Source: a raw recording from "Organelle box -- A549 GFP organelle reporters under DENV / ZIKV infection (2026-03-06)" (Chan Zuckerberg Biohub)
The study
Live human lung adenocarcinoma A549 cells, each well carrying one GFP-tagged organelle marker, were imaged in 3D every 6 h on a spinning-disk confocal in dengue-infected, Zika-infected and two uninfected wells. The collection allows organelles to be compared across conditions.

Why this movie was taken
It is one of 9 fields with this marker from Zika-infected well D3; it was not chosen for what it shows and may be uneventful. Left, grey: GFP-tagged VPS35, a marker for retromer/endosomes, as the archive's maximum projection, which may not span the cells' whole depth; gamma 0.7, reduced in size, brightest parts can saturate. Right, grey: label-free phase, one plane, same field. No channel reports which cells are infected. Only 4 frames, 0, 6, 12 and 18 h after the first; filming began a few hours after virus was added (exact delay and dose not given). 0.353 µm per pixel. Cells can move, divide or detach unseen between frames. Contrast is fixed across the compared movies; bleaching, drift and focus are uncorrected. Fields of one well may overlap and are not independent replicates.

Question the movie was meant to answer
Do VPS35-GFP signal, its distribution, or the cells' shape and number change over 18 h in the Zika-infected well, and does any change differ from uninfected or dengue-infected wells?

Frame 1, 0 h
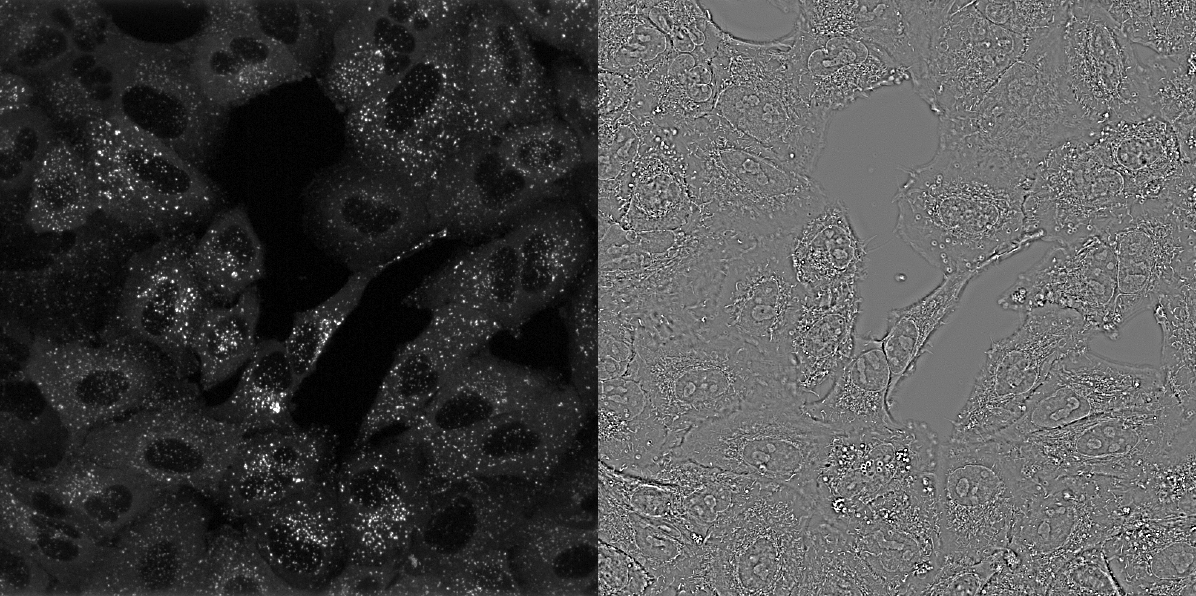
These A549 cells are running their endosomal sorting system, with VPS35-GFP marking where retromer is at work. VPS35 is the core of the retromer trimer (with VPS26 and VPS29), which is known to cycle between cytosol and endosomes, where Rab7 and SNX3 recruit it. There it rescues receptors and transporters from lysosomal degradation, returning them to the Golgi or plasma membrane. Here both pools are visible: a dim cytosolic haze that leaves the nuclei dark, and many bright puncta, the retromer-coated endosomes. Puncta that seem to lie inside nuclei are probably above or below them, flattened together by the projection.

Cells differ already. Some carry fine, scattered puncta, while others, such as those beside the central gap, hold larger, brighter endosomes clustered near the nucleus. That may reflect expression level, cell shape or endosome maturity; infection cannot be assigned to any cell.

The epithelial sheet is nearly confluent, with well-spread cells, clear nucleoli and a slender cell reaching across the gap. One cell below the gap is packed with round vesicles or droplets in phase, a possible sign of stress but not specific to Zika. Zika is known to enter through endosomes and replicate on ER membranes, so the experiment asks whether retromer's distribution or the cells themselves change as infection proceeds.

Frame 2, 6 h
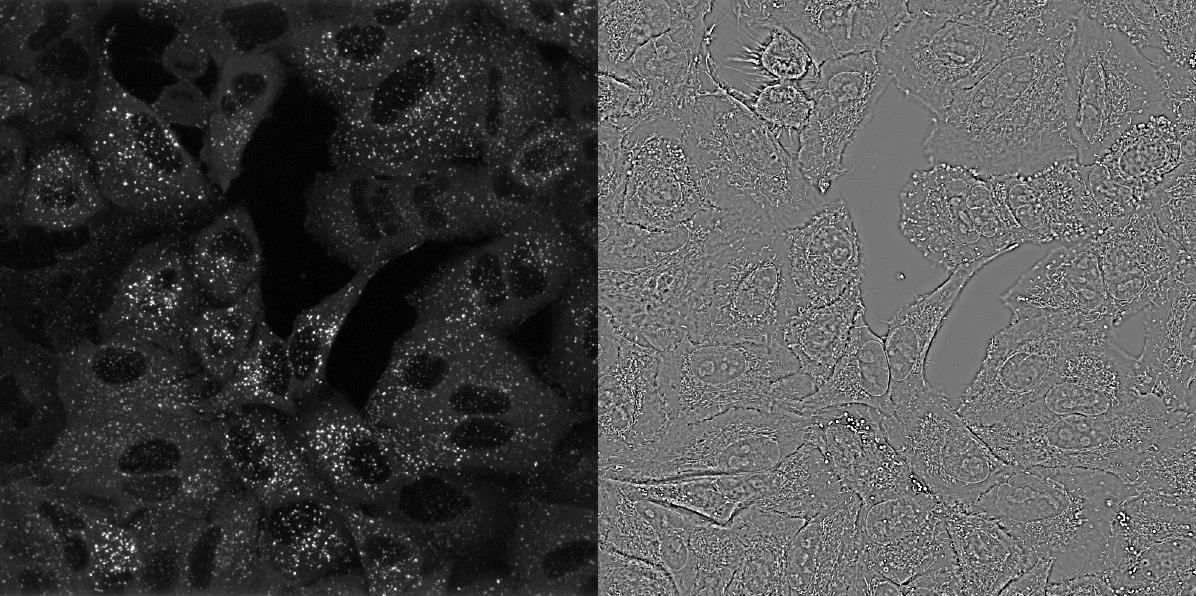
The sheet is still rearranging and one of its cells has just divided, while its retromer pool stays much the same. Cells have spread or crawled into the central gap from below and from its upper edge, and cell-free area falls from about 9% to 6% of the field. The slender bridging cell keeps its contact across the gap. Such movement is normal for A549 cells with free edges.

Near the upper edge, two small, compact cells trailing spiky retraction fibres touch at a narrow waist, where a flat, VPS35-dim cell with one large nucleus lay. VPS35 is excluded from a thin curved band in each, and the bands lie parallel about 11 µm apart. That fits separated chromosome sets in late telophase, so these are very probably daughters, with the dim signal of their likely mother. Rounding would explain the bare ground around them, which extends a gap already present at that edge.

Right of the central gap's upper part, a cell that had one nucleus now shows a closely apposed or lobed pair, with another lobed nucleus just beyond. A division or neighbours moving in could explain this.

VPS35 still marks discrete endosomes over a haze. Beside the bridging cell, the tight perinuclear clump has loosened and lies on another side of the nucleus, probably following the microtubule-organising centre. The vesicle-packed patch below the gap is smaller in phase. None of this points specifically to Zika.

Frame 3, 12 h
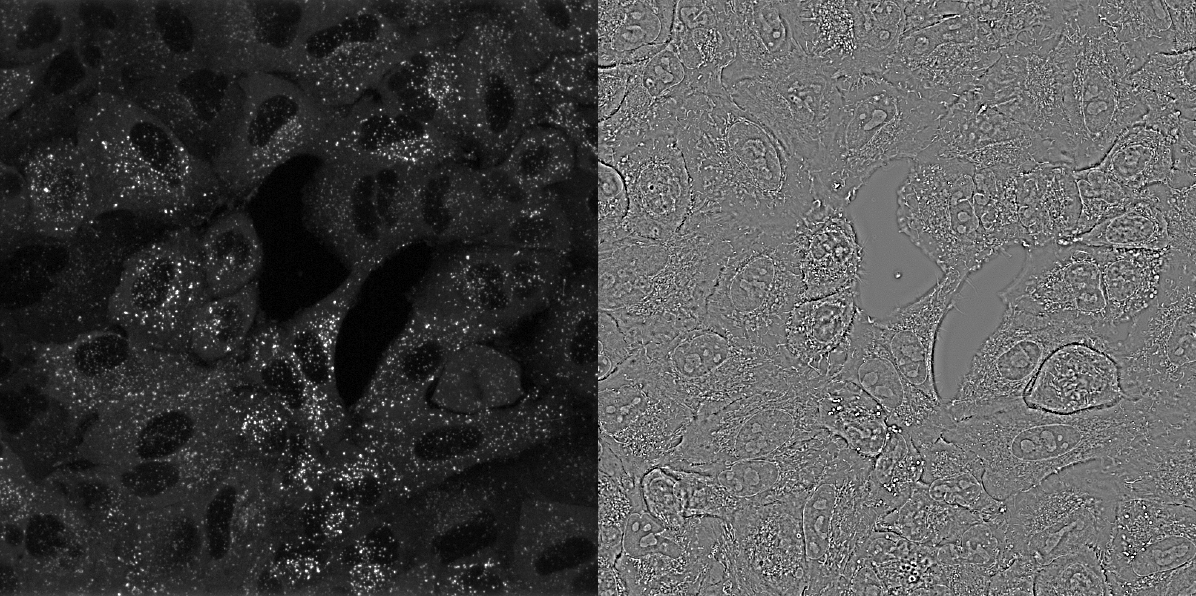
The sheet is closing its gaps, and retromer stays on discrete endosomes as the cells move. Cells have spread across the upper end of the central gap and joined above it, leaving about 3–4% of the field cell-free. The smooth, curved edge left there suggests tension, perhaps from actin. The bridging cell still holds its contact, with endosomes clustered along the same side of its nucleus.

The gap near the upper edge has also filled. The two compact daughters are no longer recognisable, and spread, VPS35-dim cytoplasm with a lobed nucleus lies there. That fits respreading after division, though the cells were not followed.

Right of the gap, one cell has rounded up with a thick phase outline. Its VPS35 haze fills the cell, with fine puncta and no rounded dark nucleus, but a thin dark band about 10 µm long crosses its middle. This is probably a metaphase plate seen edge-on: once the nuclear envelope breaks down, cytosolic protein mixes through the cell while condensed chromosomes exclude it. Mitosis therefore fits better than cytopathic rounding.

Vesicle-packed cytoplasm persists below the gap, so it was not simply cleared. No sheet-wide retromer change points to Zika.

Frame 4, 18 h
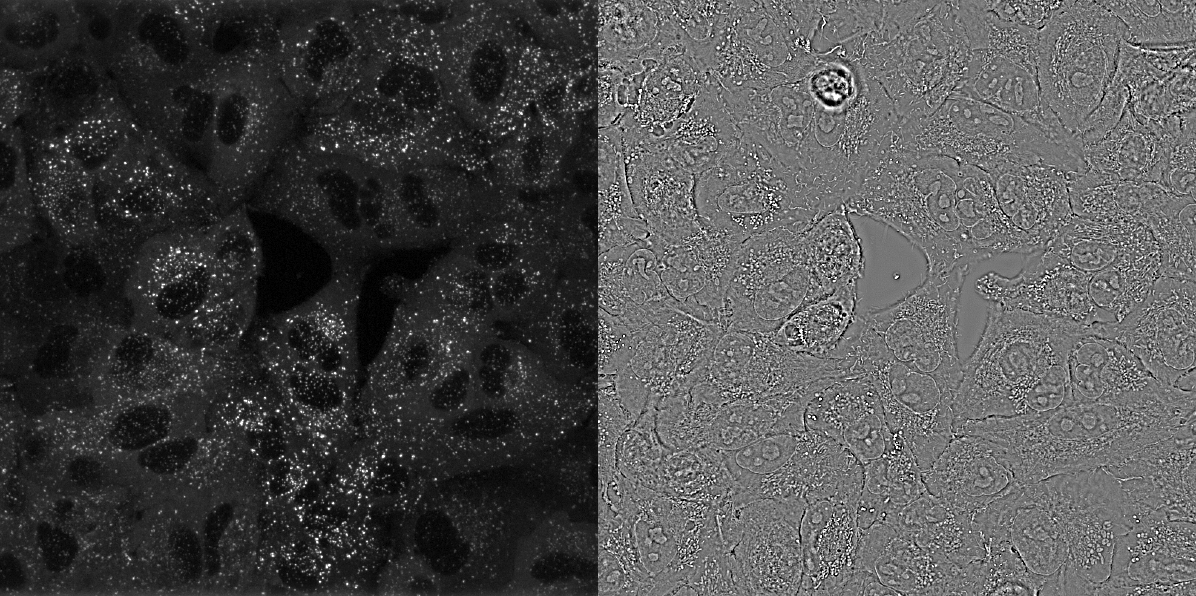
The sheet keeps spreading, and retromer still sits on discrete endosomes over a cytosolic haze. Where the rounded cell stood right of the gap, two dark nuclei, one of them bilobed, now lie on either side of a cell border in flat cytoplasm. These are probably its daughters, supporting mitosis over cytopathic rounding, although their separation fell between frames.

Neighbours narrow the central gap to about 1–2% of the field. From its right bank, one cell extends a short, knob-ended lobe at a corner that was pointed before. The knob holds phase-granular organelles and fine VPS35 puncta, unlike a thin, organelle-free lamella, so it may be a thick protrusion or a tail being retracted. The bridging cell has broadened and still holds its contact. Left of the gap, a cell has gathered its endosomes into a cap on one side of its nucleus, perhaps as its microtubule-organising centre moved. Beside it, a smaller cell has become more compact, with a thick phase outline and round vacuoles; rounding before division or stress could both do this.

Near the upper edge, a small, round, refractile body now overlies the sheet with no matching bright VPS35 signal. It is probably a dying or detached cell, but one such body does not indicate Zika killing. Over 18 h, this field shows no sheet-wide retromer collapse and no obvious cell loss.

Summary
A549 cells use retromer to rescue receptors and transporters from degradation. VPS35, its core subunit, is known to cycle between cytosol and endosomes, and both pools stay visible throughout as a dim haze and bright puncta. At 0 h the sheet is nearly confluent around a central gap, and cells already differ in endosome brightness and clustering. By 6 h cells have entered the gap, and near the upper edge two compact cells with parallel VPS35-excluding bands are very probably daughters in late telophase. By 12 h that area has filled, the central gap has closed from above, and a rounded cell with a thin VPS35-poor band is probably in metaphase. By 18 h a pair of nuclei across a cell border occupies its place. Cell-free area falls from about 9% to 1–2%, and one refractile body, probably a dying or detached cell, appears. Individual cells reposition their endosomes, probably as their microtubule-organising centres move, without a sheet-wide change in retromer.

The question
Partly. In this field VPS35 stays on discrete endosomes, with no obvious loss, clustering or dispersal. Bright puncta per 1,000 µm² of cell area go from about 14 to 16 over 18 h. The same count goes from 17 to 20 in another field of this Zika well, from 13 to 16 and 15 to 17 in one field from each uninfected well, and from 18 to 18 and 14 to 11 in two dengue fields. The Zika fields thus change much as the uninfected ones do; the mixed dengue fields are too few to call a difference. Shape changes come from spreading, gap closure and probable mitosis. Gaps shrink in every field compared, but the uninfected fields started with about 30% bare area against 3–9% in the infected ones, so density confounds comparison. Cell number was not reliably counted. One low-dose study found wild-type A549 confluency unaffected by Zika over six days (PMC7349056), so an intact sheet does not mean absence of infection. Infected cells are unmarked and filming began after virus was added, so a small, early or infected-cell-only effect could be missed.

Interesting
1. The cell right of the gap's upper part shows one nucleus at 0 h, but closely paired or lobed nuclei from 6 to 18 h, with another lobed nucleus just beyond. This could mean faulty division, nuclear lobing or neighbours moving in; confidence is low to moderate. Lobed or multiple nuclei also occur elsewhere here at 0 h and in uninfected fields, so they are not specific to Zika. A DNA and membrane stain with frequent imaging would distinguish the causes.

2. Bright endosomes are concentrated below the gap, near the vesicle-packed cytoplasm, from the start: about 29 per 1,000 µm² at 0 h and 36 at 18 h, against 12–14 elsewhere. This might reflect related cells with high reporter expression, or shared endolysosomal stress. The grouping is clear, its cause is not, and its presence at 0 h argues against a late response to infection. Lineage tracking, LAMP1 and lipid-droplet staining, and a Zika envelope or NS protein stain would test these.

3. The bridging cell keeps its contact across the gap for 18 h while broadening. Stable adhesion might guide gap closure; confidence is moderate for persistence and low for function. E-cadherin and actin imaging, then laser cutting of the bridge, could test this.

